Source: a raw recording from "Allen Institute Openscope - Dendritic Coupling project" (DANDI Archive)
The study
The authors image layer 2/3 or layer 5 pyramidal neurons at two depths at once in awake, head-fixed mice free to run on a wheel, to ask whether coupling between apical dendrites and somata depends on how well visual input matches predictions.

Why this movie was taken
It belongs to the set with regular Gabor sequences without violations. Male mouse 690226 (Cux2-CreERT2;Camk2a-tTA;Ai93, 125 days), posteromedial visual area; GCaMP6f in layer 2/3 pyramidal neurons brightens as calcium rises with activity. Left: nominal 48 µm, aimed at apical dendrites (may include upper somata). Right: nominal 174 µm, aimed at cell bodies. Contrast is fixed, set separately per panel; a bright cell can ghost at the same spot in the other panel. Clip 0 to 50.11 s, 160 frames, each averaging 3 raw frames (9.5 Hz), about 0.31 s apart, so single 0.3 s images are barely resolved. Motion-corrected and denoised by the authors; scale not recorded. Blank screen 0 to 9.8 s, then Gabor sequences ('rotate' block; four 0.3 s images plus 0.3 s blank, every 1.5 s). The mouse runs throughout (2.5 s means 12 to 37 cm/s).

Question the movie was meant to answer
What activity appears in each plane during blank screen and regular Gabor sequences, and is any of it related between planes?

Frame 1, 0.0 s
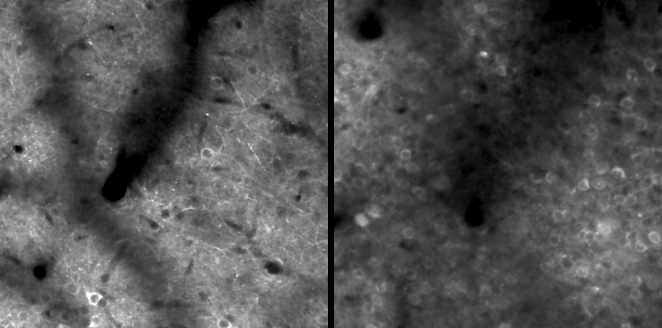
Layer 2/3 pyramidal neurons of a higher visual area are being sampled at two depths. Their apical dendrites gather largely feedback and modulatory input near the surface, while the cell bodies below combine it with input to the basal dendrites and fire. Spikes can travel back up the dendrite and dendritic events can spread down, each admitting calcium that GCaMP6f reports. The experiment will ask how closely the two compartments follow each other, first without a stimulus and then during predictable Gabor sequences.

In the shallow plane, fine processes and bright points form a dense mesh of dendrites and probably axons, with a few ring-shaped upper somata among them. In the deep plane, many somata appear as rings because the indicator fills the cytoplasm but is largely excluded from the nucleus. Two neighbouring cells in the close-up are filled instead, possibly because indicator has entered their nuclei, so their brightness need not mean firing. Blood vessels carry no indicator and absorb light, so they leave dark gaps and shade the tissue beneath.

The screen is blank and the mouse is running, which often raises excitability in mouse visual cortex. One frame cannot separate activity from resting expression, so this serves as the baseline.

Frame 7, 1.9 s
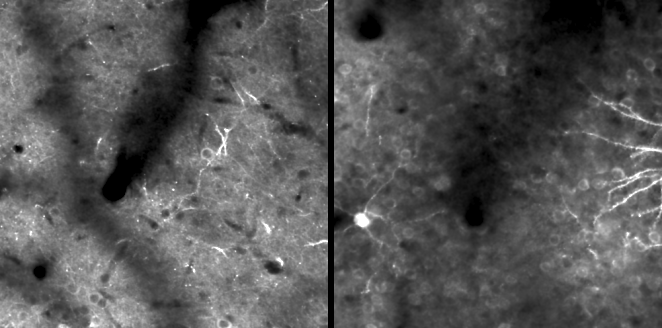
Without any visual stimulus, at least two deep neurons produce large calcium events that fill their arbors, probably bursts of spikes travelling back into the dendrites. Many branches converging on a cell just outside the field brighten together, faintly by 1.6 s and strongly at 1.9 s. That shared rise favours a cell-wide event over separate synaptic inputs, though a dendritic plateau could contribute. At 1.9 s one of the two filled somata also flares, revealing dendrites radiating from it, and a detached vertical process brightens with it.

The shallow plane has a broad event in the same image. A forked dendrite beside a ring-shaped upper soma, a segment by the small vessel, another across the large vessel and branches at the field's edge all rise at once, as one apical tuft or several cells with shared input would. No link to the active deep cells can be traced, and images 0.3 s apart cannot tell which compartment led. The shapes do not match the deep arbors, arguing against ghosting.

The first frame was not a resting baseline: the bright shallow soma loses about half its extra signal by 1.3 s, so it probably held residual calcium. Most deep somata stay quiet, yet several large events share this one image.

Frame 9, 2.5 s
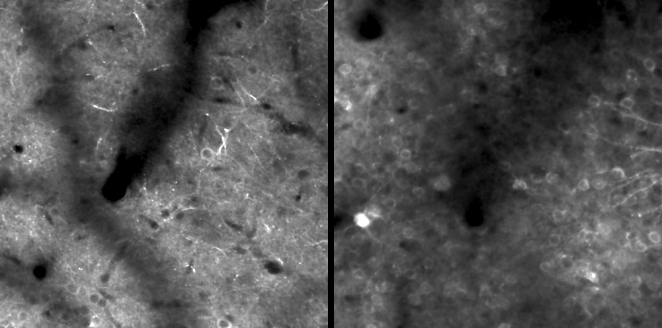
The large event in the deep cell just outside the field is ending: all its branches dim together, already weaker at 2.2 s and faint by 2.5 s. This shared decline strengthens the cell-wide reading, with calcium being pumped out and buffered once spiking stops. The filled soma stays bright while its radiating dendrites fade. Thin dendrites have more membrane per volume and usually clear calcium faster, though display saturation could hide somatic dimming.

A blurred soma beside the central vessel, rising since 1.9 s, peaks at 2.2 s and stays above its earlier level. Two short shallow segments beside the large vessel rise and fall with it, a possible dendritic partner. By 2.5 s other deep somata rise, including the filled cell's neighbour.

The broad shallow event peaks at 2.2 s, reaching the forked dendrite's lower stretch, then declines across the set, the fork lasting longest. Two other segments near the large vessel are clear by 2.5 s. Both planes are thus active without stimulus. The soma beside the vessel offers one plausible pair across planes, but a single coincidence cannot show that the two belong to the same neuron.

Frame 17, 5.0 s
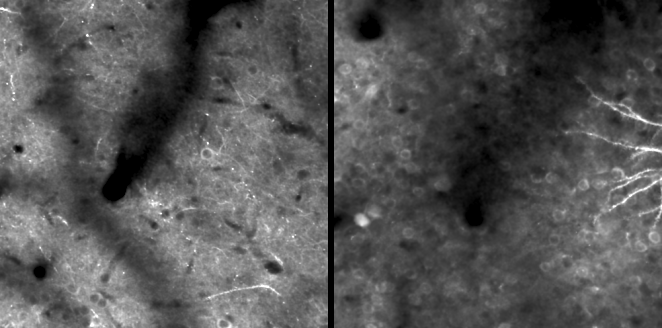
The deep neuron just outside the field fires again without visual input. Its branches lie near resting brightness from about 3.5 to 4.1 s, rise together by 4.7 s, and are intense out to their thin ends at 5.0 s. This second whole-arbor rise, still building over at least 0.3 s, best fits a spike burst that invades the dendrites while calcium accumulates. A dendritic plateau could add to it, but the soma that would tell is out of view.

The earlier active cells recover: the soma beside the central vessel fades by 2.8 s. The filled soma declines more slowly, probably because indicator in its nucleus reports a lagging calcium signal, or because some spiking continues.

A weaker event links the planes. Around 4.7 s, two deep dendrites flanking a blurred soma brighten together with a branching dendrite and a short segment in the shallow plane, as parts of one neuron might. Elsewhere the forked dendrite is quiet, and a long curved shallow branch, faint at 4.7 s, is bright at 5.0 s alongside the deep arbor. Single coincidences cannot show a shared neuron or drive.

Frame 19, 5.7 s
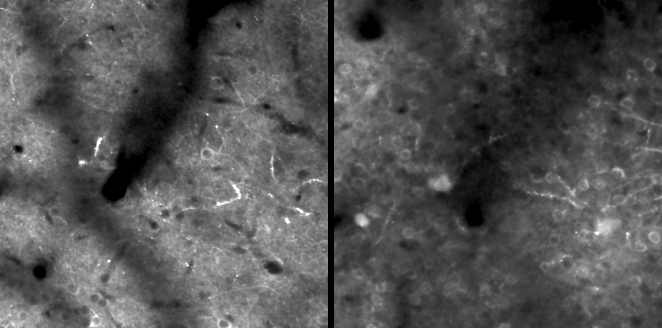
Two other deep neurons now fire as the large arbor recovers, giving the clearest hint yet of a link between planes. The arbor outside the field dims along all its branches by 5.4 s and further by 5.7 s, while the long curved shallow branch fades alongside it.

The soma beside the central vessel begins brightening again by 5.4 s and is strong at 5.7 s, when thin processes also light up around it. Farther from the vessel, a slightly out-of-focus soma flares at 5.7 s together with dendrites that point toward it. With soma and dendrites rising in the same image, a spike burst spreading back through the cell is likely.

In the shallow plane, the two segments beside the large vessel brighten from 5.4 s, as they did around 2.2 s when the same deep soma was active. That repeat strengthens the pairing. Several other segments appear at 5.7 s, roughly above the second soma. Apical tufts would lie this way, and the shapes differ from the somata, arguing against ghosts. No connecting trunk is visible and the order is unresolved. The screen is still blank, so this shared activity needs no visual pattern.

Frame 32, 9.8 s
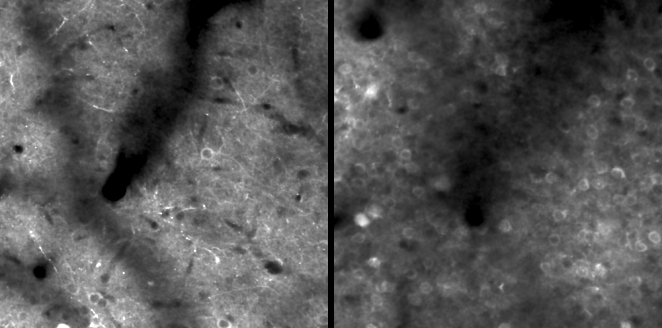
One deep neuron gives the best evidence so far of linked planes, because it activates repeatedly with the same shallow partners. After a weaker joint event near 4.7 s, its flanking dendrites are bright by 6.9 s, and its slightly blurred soma reaches its strongest level at 7.6 s. A branching dendrite and a short segment in the shallow plane light up over the same period. The dendrites dim by 8.5 s, and the set peaks again, more weakly, at 9.5 s, while the screen is still blank. Three matching events favour one neuron's apical tuft, though shared input to separate cells remains possible. The apparent dendritic lead may only reflect faster calcium changes in thin branches.

Not every cell shows a partner. The filled soma flares at 7.6 s with its radiating dendrites, without a clear shallow match. The soma beside the vessel decays over seconds, long after its processes fade, consistent with slower somatic clearance.

From about 9.5 s the diffuse signal between cells climbs in both planes, at or just before the listed stimulus onset, and at 9.8 s another deep soma and a beaded shallow branch brighten. None of this can yet be called a visual response.

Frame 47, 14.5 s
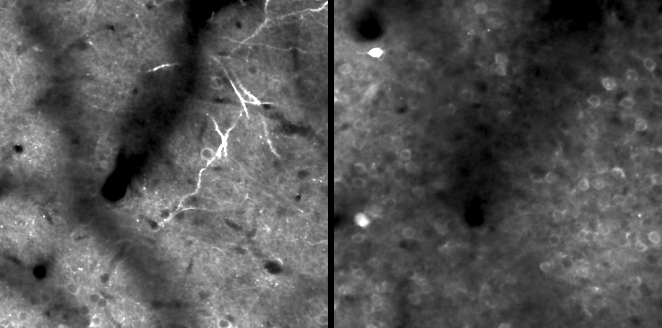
With the Gabor sequences running, several structures begin to repeat at the 1.5 s sequence cycle, which suggests visual responses. A deep soma beside the vessel opening at the corner of the field, silent during the blank, flares at 11.3, 12.9 and 14.5 s, each rise starting as a sequence ends. Shallow branches repeat too, at other stages. A long thin process peaks at 10.7, 12.3 and 13.6 s, late in each sequence, and two segments near the large vessel peak early, at 10.1, 11.7 and, weakly, 13.2 s. Those segments also fired in the blank, and slow calcium signals cannot reveal which image matters.

Other activity is irregular: a soma near the central vessel flares with a dendrite at 10.7 s and fades by 12.0 s. The edge neuron's proximal wedge brightens at 12.6 and 13.9 s while its visible branches stay dark, perhaps firing too modest to light them, or another cell.

Between 13.9 and 14.5 s, the broad shallow set seen around 2 s lights up again in the same pattern, favouring one apical tuft, or a few that act together, invaded by spikes or generating dendritic calcium spikes. No deep soma matches clearly; the parent may lie between planes.

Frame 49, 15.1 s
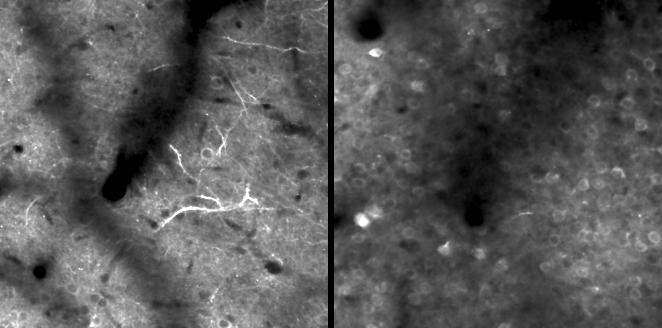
The broad dendritic event is ending while a second, separate set of shallow branches takes over. The large arbor dims along most of its length at 14.8 s and is faint by 15.1 s, consistent with calcium clearing after a brief shared event. Meanwhile the branched dendrite at its lower edge, only starting to brighten at 14.8 s, becomes intense at 15.1 s along with another branch near the large vessel. The two sets converge near the same spot but peak at different times, favouring different neurons over one tuft, though branch-specific activation is possible.

In the deep plane, two somata below the central vessel opening rise at 14.8 s and are clear at 15.1 s. One had already flashed alone at 13.9 s, before the branched dendrite moved; the other is newly active. The new dendrite thickens toward the latter, a plausible parent, but no trunk is visible. A thin deep process matching the dendrite's position is probably its ghost.

The neuron with the sequence-like rhythm dims again by 15.1 s, as expected, while the filled soma's neighbour brightens. The long thin shallow process brightens once more, again about 1.5 s after its last peak. Slow calcium signals still cannot assign this to a particular Gabor image.

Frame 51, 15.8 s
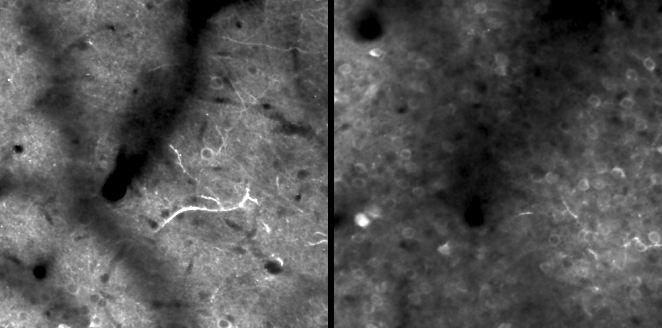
Activity moves on to another group of dendrites, now appearing in both planes. Short shallow segments toward the lower side of the field, faint at 15.4 s, are clear by 15.8 s, when several thin deep processes also light up, including one beside a ring-shaped soma. This could be a cell-wide event reaching both upper and lower dendrites. However, the deep process beside that soma partly overlaps a bright shallow segment, so some ghosting is possible there, and no trunk joins them.

The branched shallow dendrite stays intense while its side branches begin to fade. At 15.4 s, a thin bright link appears to connect it to the branch near the large vessel, suggesting that these two belong to one tuft. Its proposed parent soma has already faded by 15.8 s. Since somata usually clear calcium more slowly than dendrites, that weakens the pairing, although prolonged dendritic calcium entry could explain the mismatch.

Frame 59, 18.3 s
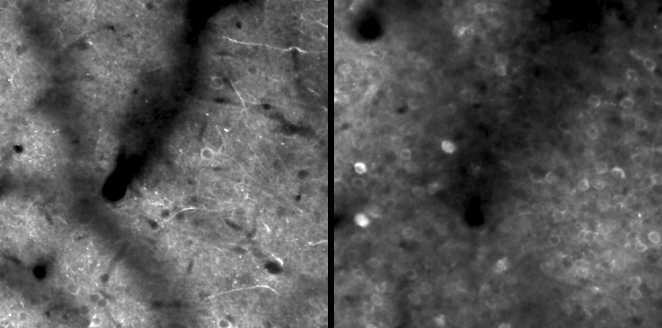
Dendritic events pass rapidly from branch to branch, mostly without clear somatic partners. Two aligned shallow segments brighten at 17.3 s, when deep somata are mostly quieting. A long curved branch follows at 18.0 s, then the long thin process that kept time with the sequences at 18.3 s. Their somata may lie outside the imaged planes, though local dendritic events remain possible.

The thick branched dendrite does not simply stay bright. It falls to about half its peak by 16.4 s, while its companion near the large vessel almost recovers, then both rise again at 17.0 s and are mostly dim by 18.0 s. Two separate activations about 1.6 s apart fit better than one prolonged plateau, and support the pair as one tuft. The short shallow segments and deep processes seen earlier vanish by 16.7 s.

One deep neuron above the filled soma flares at 17.0 s and again at 18.3 s. Two flares cannot establish locking, but the diffuse signal of fine processes in both planes crests at 13.6, 15.1, 16.7 and 18.3 s, close to the sequence interval. That favours shared visual drive. A different soma, beside the central vessel's shadow, becomes active by 18.0 s.

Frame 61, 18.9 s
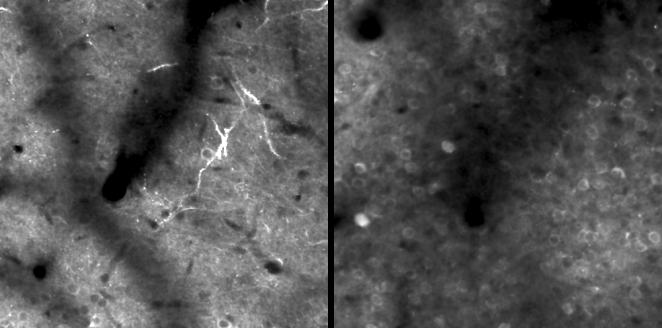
A strong dendritic event sweeps through the shallow plane as the deep somata quieten, so the two compartments part ways clearly here. The branched dendrite beside a ring-shaped upper soma and a segment near the small vessel brighten faintly by 18.6 s, then become intense at 18.9 s, with a further branch beyond that vessel, a segment across the large vessel and branches at the field's edge. This is the same set that lit at 2.2 and 14.5 s. A third repeat makes chance overlap of unrelated cells unlikely; one tuft, or a few that act together, probably received back-propagating spikes or generated dendritic calcium spikes. In deeper-lying layer 5 cells of mouse visual cortex, tuft signals are likewise dominated by widespread, correlated transients (PMC6974354). The neighbouring ring-shaped soma hardly changes, so it is probably not the parent.

The earlier long branches fade meanwhile. In the deep plane, the soma above the filled one and the soma by the central vessel dim, while the filled soma stays bright. No deep soma shows a matching sustained rise; the parents may lie between planes or outside the field. The event crests close to the start of a sequence, as at 14.5 s, but it also occurred in the blank.

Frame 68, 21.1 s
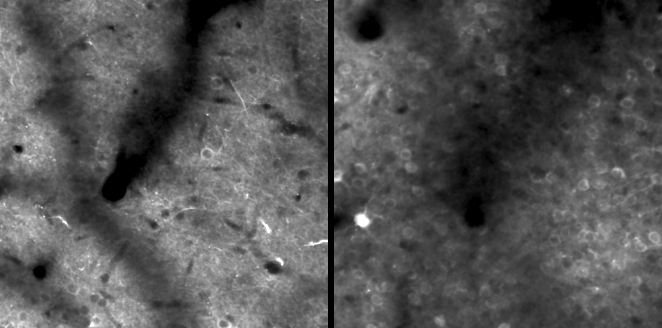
The broad dendritic event shuts down quickly, and a few separate cells then take over. The branched dendrite and the segments near the small vessel begin to dim by 19.2 s, fall to about a third of their peak by 19.5 s and are near rest by 20.2 s. This fits calcium clearing after one brief event without prolonged entry.

A deep neuron at the field's edge, above the filled soma, rises by 20.2 s and peaks around 20.5 s with a process leaving it, probably a spike burst invading its dendrites. Shallow processes at the same edge brighten at 20.2 to 20.5 s and fade before the soma, making a plausible pair. A straight shallow branch instead peaks at 20.8 s without an evident somatic partner.

The filled soma, steady until 20.5 s, flares with its radiating dendrites at 21.1 s. A nearby shallow segment is bright then, but also flashed at 19.5 s without it, which weakens that match. Other shallow segments light up at 21.1 s, so the coincidence may be chance. These events show no clear sequence locking, although the diffuse signal keeps cresting about once per sequence, near 19.7 and 21.1 s.

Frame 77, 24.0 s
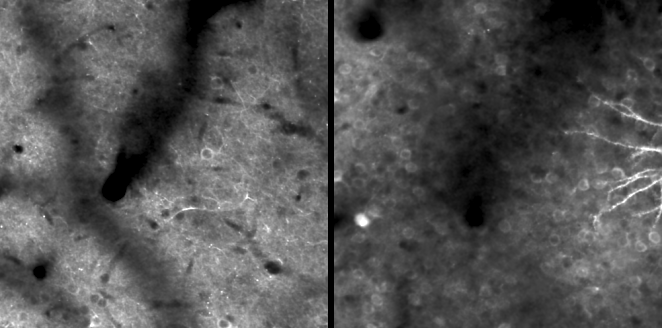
The deep neuron just outside the field fires its third whole-arbor event, the first since the Gabor sequences began. Its branches are near rest through 23.3 s, yet by 24.0 s all are bright to their thin ends, again fitting a spike burst spreading through the cell, possibly with a dendritic plateau. Similar events during the blank show that this cell does not need the stimulus, and one event cannot reveal visual drive.

The shallow plane is active just before it. The thick branched dendrite and its companion, last active at 15 to 17 s, rise by 23.0 s and peak around 23.3 s, then weaken by 24.0 s as the deep arbor lights up. That mismatch argues against one shared event, though separate tuft activity before somatic firing remains possible. The neuron's own tuft may lie outside the field.

Several deep somata fire first: one near the arbor flares at 21.4 s and another left of the central vessel at 22.1 s, both without a clear shallow partner. The neuron that fired in rhythm with the early sequences flares again, rising from 21.4 s and peaking at 21.7 s. It skipped several sequences, but the rise again begins as one ends.

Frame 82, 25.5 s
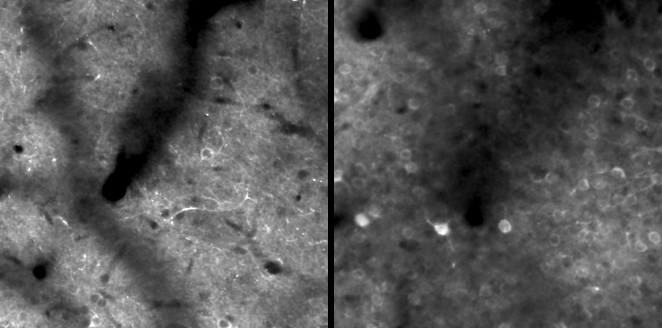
The large arbor recovers, and firing passes to two deep neurons flanking the vessel opening. Its branches stay bright at 24.3 s, fade sharply by 24.6 s and are only faint by 24.9 s. The thin ends go first, while the thick stretch nearest the unseen soma lasts longest, as expected where membrane is sparse relative to volume.

Of the two flanking cells, one is clearly up by 25.2 s. The other, just rising then, flares at 25.5 s as processes leaving it light up, probably a spike burst invading its dendrites. They also flared close together at 10.1 and 10.7 s, so they may share input, but the first has fired alone in between and two near-coincidences cannot show visual drive. Another soma flashes only around 24.9 s.

In the shallow plane, the thick branched dendrite never went dark and strengthens again at 25.2 to 25.5 s. One end lies almost above the first of these somata, and both also rose around 17.0 s, making a plausible pair. However, the dendrite peaked at 15.4 and 23.3 s while that soma was quiet, so the coupling is at best partial. The large vessel probably hides much of the tissue above the second soma.

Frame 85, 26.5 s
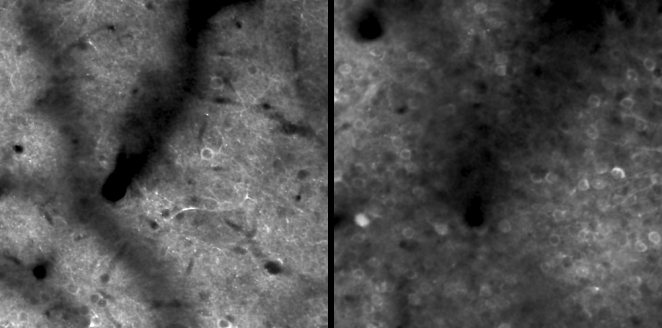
The two deep neurons flanking the vessel opening stop firing and recover over about a second. In the cell with visible processes, the lower one is nearly gone by 25.8 s and the upper one faint by 26.2 s, while the soma is only moderately bright then and close to rest at 26.5 s. This dendrite-first decline fits a brief burst followed by calcium clearance. The other soma also fades steadily, so neither cell shows renewed firing.

The thick shallow branch instead strengthens at 25.8 s, out to its fork, and its usual companion beside the large vessel lights up with it. It then dims but remains visible at 26.5 s, when the soma proposed as its partner is almost at rest. That further weakens the pairing, though sustained dendritic calcium entry, from a plateau for instance, could outlast somatic firing. The parent may equally be another, unseen cell.

The filled soma has settled back to one of its lowest levels by 26.5 s. It still looks bright because indicator fills it at rest, not because it is firing. A soma in the vessel's shadow flashes only around 25.8 s.

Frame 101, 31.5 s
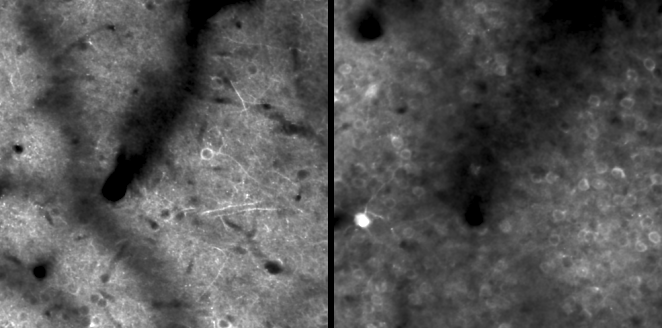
The deep neuron that repeatedly activated with shallow partners during the blank does so again, the firmest cross-plane link of the clip so far. At 28.0 s its flanking dendrites light up around the blurred soma, while the same branching dendrite and short segment flare in the shallow plane, as at 4.7, 7.2 and 9.5 s. A fourth matching event, with shapes that differ between planes, makes chance or ghosting unlikely and favours one neuron with its apical tuft. The dendrites fade by 29.0 s and the soma more slowly. No trunk is visible, so tightly co-active cells remain possible.

The thick shallow branch rises once more at 27.4 s, fades at 28.0 s and is nearly gone by 29.0 s, while its proposed soma stays at rest. Another parent is more likely. At 28.4 s a soma directly below the central vessel opening flares strongly and briefly.

The filled soma partly rises at 29.6 s, then flares at 31.5 s with dendrites radiating from it, so it probably fires a burst. The shallow branches newly bright then lie far away, so again it lacks a clear partner. The straight shallow dendrite peaks near 31.0 s, soon after a sequence starts.

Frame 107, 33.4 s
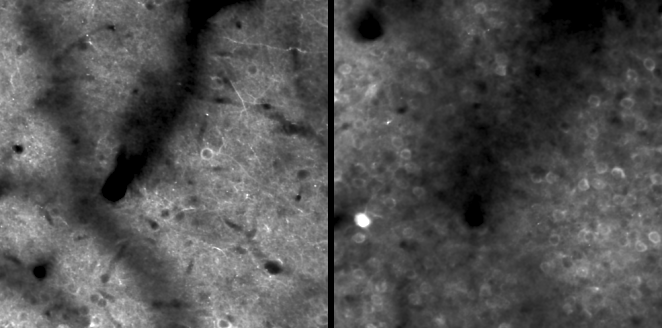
A wide rise in activity passes through both planes: the diffuse signal of fine processes crests at 31.8 s, about 8% above its 30.9 s level in the shallow plane and 10% in the deep one. It comes at the usual stage of the sequence but is unusually large, so an arousal change may add to it. Within it, an upper pyramidal soma and its own processes activate together. This ring-shaped cell, dark at 31.5 s, flares at 31.8 s with thin processes extending from it and is near rest by 32.5 s. A brief spike burst invading its dendrites is likely.

Between planes the match remains poor. The two long parallel shallow branches stay bright through 32.1 s and collapse by 32.5 s, while a diagonal branch peaks at 31.8 s and the straight forked one at 32.5 s. Two deep somata flash around 32.5 s without convincing partners. The filled soma stays near its peak to 33.4 s, with a small second rise after 32.8 s, so firing probably continues although its far dendrites fade.

By 33.1 s the long thin process lights up again, late in a sequence as before; it may be an axon or fine dendrite and has no identifiable parent.

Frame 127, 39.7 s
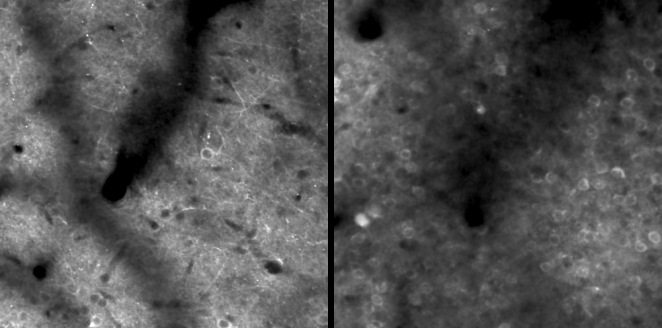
Somatic firing and dendritic events take turns across cells, but some keep time with the Gabor sequences. The straight forked shallow dendrite flares at 34.0 and 35.6 s, following its peaks at 30.9 and 32.5 s: four successive sequences, each time within about 0.3 s of the start. It is dim at 36.6 s and peaks out of step at 37.8 s, so the locking is loose. The neuron beside the corner vessel opening, rhythmic early on, is intense at 35.3 to 35.6 s and nearly gone by 36.6 s, its rise again starting as a sequence ends. These two flare together once, but the soma missed the dendrite's other peaks, so they are probably separate cells. A long curved shallow branch, bright at 34.4 s, lacks a clear parent.

At 38.8 s a soma at the field's edge flares as beaded shallow processes brighten nearby, a plausible but single pairing. By 39.7 s it has dimmed and a soma in the central vessel's shadow is active.

The filled soma rises again at 36.6 s with a visible dendrite, then declines over about three seconds, fitting slow clearance after its firing drops. Its neighbour becomes more active meanwhile.

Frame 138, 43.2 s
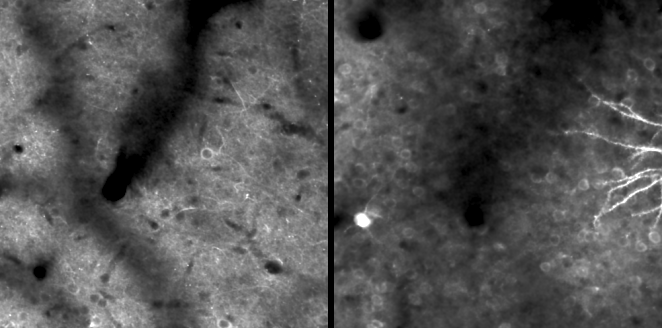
The deep neuron just outside the field fires its fourth whole-arbor event while the shallow plane is comparatively quiet. Its branches stay near rest through 42.5 s and are intense to their thin ends at 43.2 s, again fitting a spike burst with a possible dendritic plateau. The filled soma, already rising at 42.2 s, flares with its radiating dendrites at 43.2 s. These two cells also flared together at 1.9 s, so occasional shared drive is possible, but neither has a clear shallow partner now.

A better link comes just before. At 42.2 s the blurred soma beside the central vessel brightens modestly with the same two shallow segments that rose with it at 2.2 and 5.7 s. A third match makes one neuron and its tuft plausible, though no trunk shows.

Two other shallow branches near the large vessel light up together at 40.0 s, dim by 41.0 s and return at 41.6 s, and a deep soma at the field's edge peaks both times. That pairing is weak: the soma fired at 38.8 s with little branch response, and the branches fired often before without it. Both peak early in a sequence, so shared visual timing may explain the match.

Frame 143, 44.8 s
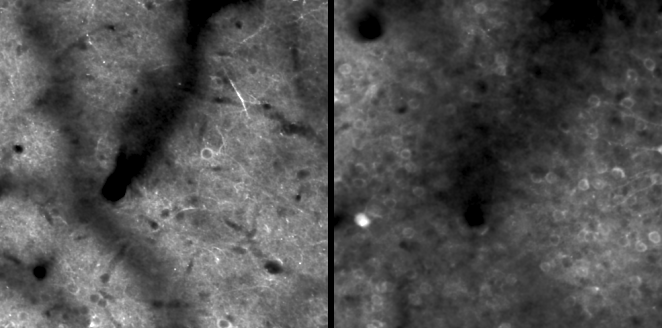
The deep neuron at the field's edge stops bursting and clears its calcium, showing its dendrite-first recovery more directly than before. Its branches dim together from 43.5 s, thin ends first, and are faint by 44.1 s. Yet a thick wedge where one branch meets the field's edge, probably the proximal dendrite or rim of the soma, is brightest around 44.1 s and fades only by 44.8 s. No sideways movement is evident, so the somatic signal may really peak later, or firing continues without reaching the branches. The wedge also brightened without them at 12.6 and 13.9 s; a neighbouring cell cannot be excluded. The filled soma likewise loses its visible dendrites first and then dims slowly.

Other deep somata fire only in passing: one above the filled soma peaks at 43.8 s, and another at the lower edge flares at 42.5 and again around 44.1 s.

The straight shallow dendrite flares again at 44.8 s, early in a sequence as in most of its flares, but its other fork arm barely changes. Branch-specific calcium entry is possible, or the "fork" may be two crossing processes. No deep soma rises with it.

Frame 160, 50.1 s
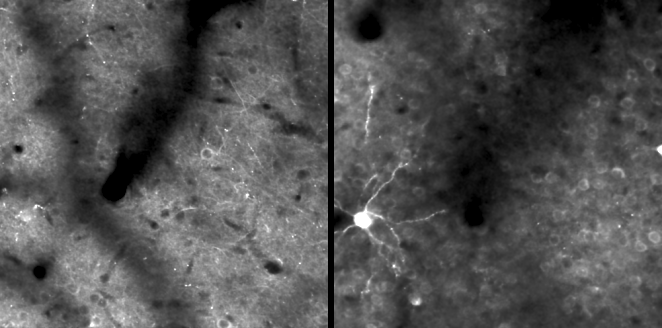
The filled deep neuron ends the clip with its most extensive visible event. Its soma is steady through 49.2 s, with faint dendrites, then by 50.1 s saturates while many branches light far outward, as a strong spike burst invading the dendrites would produce. The detached vertical process brightens with it, as at 1.9 s and around 42.5 s, so it is probably its own dendrite. Small shallow segments over the soma glow too, some already bright at 49.2 s; they are possible tuft branches, though ghosting may contribute. The edge neuron's proximal wedge is bright but its branches are not, so another shared burst is uncertain.

Earlier, the branched shallow dendrite beside the ring-shaped soma flares at 47.3 s with the rest of its set, for the fourth time after 2.2, 14.5 and 18.9 s, and is quiet by 48.2 s. A single tuft or recurring ensemble is likely, again without a deep partner. A deep soma near the large vessel flares strongly at 48.8 s.

The neuron beside the corner vessel fires again at 46.0 s, rising once more as a sequence ends. All its flares came during the sequences and began at a similar stage, so a visual response is likely though unreliable.

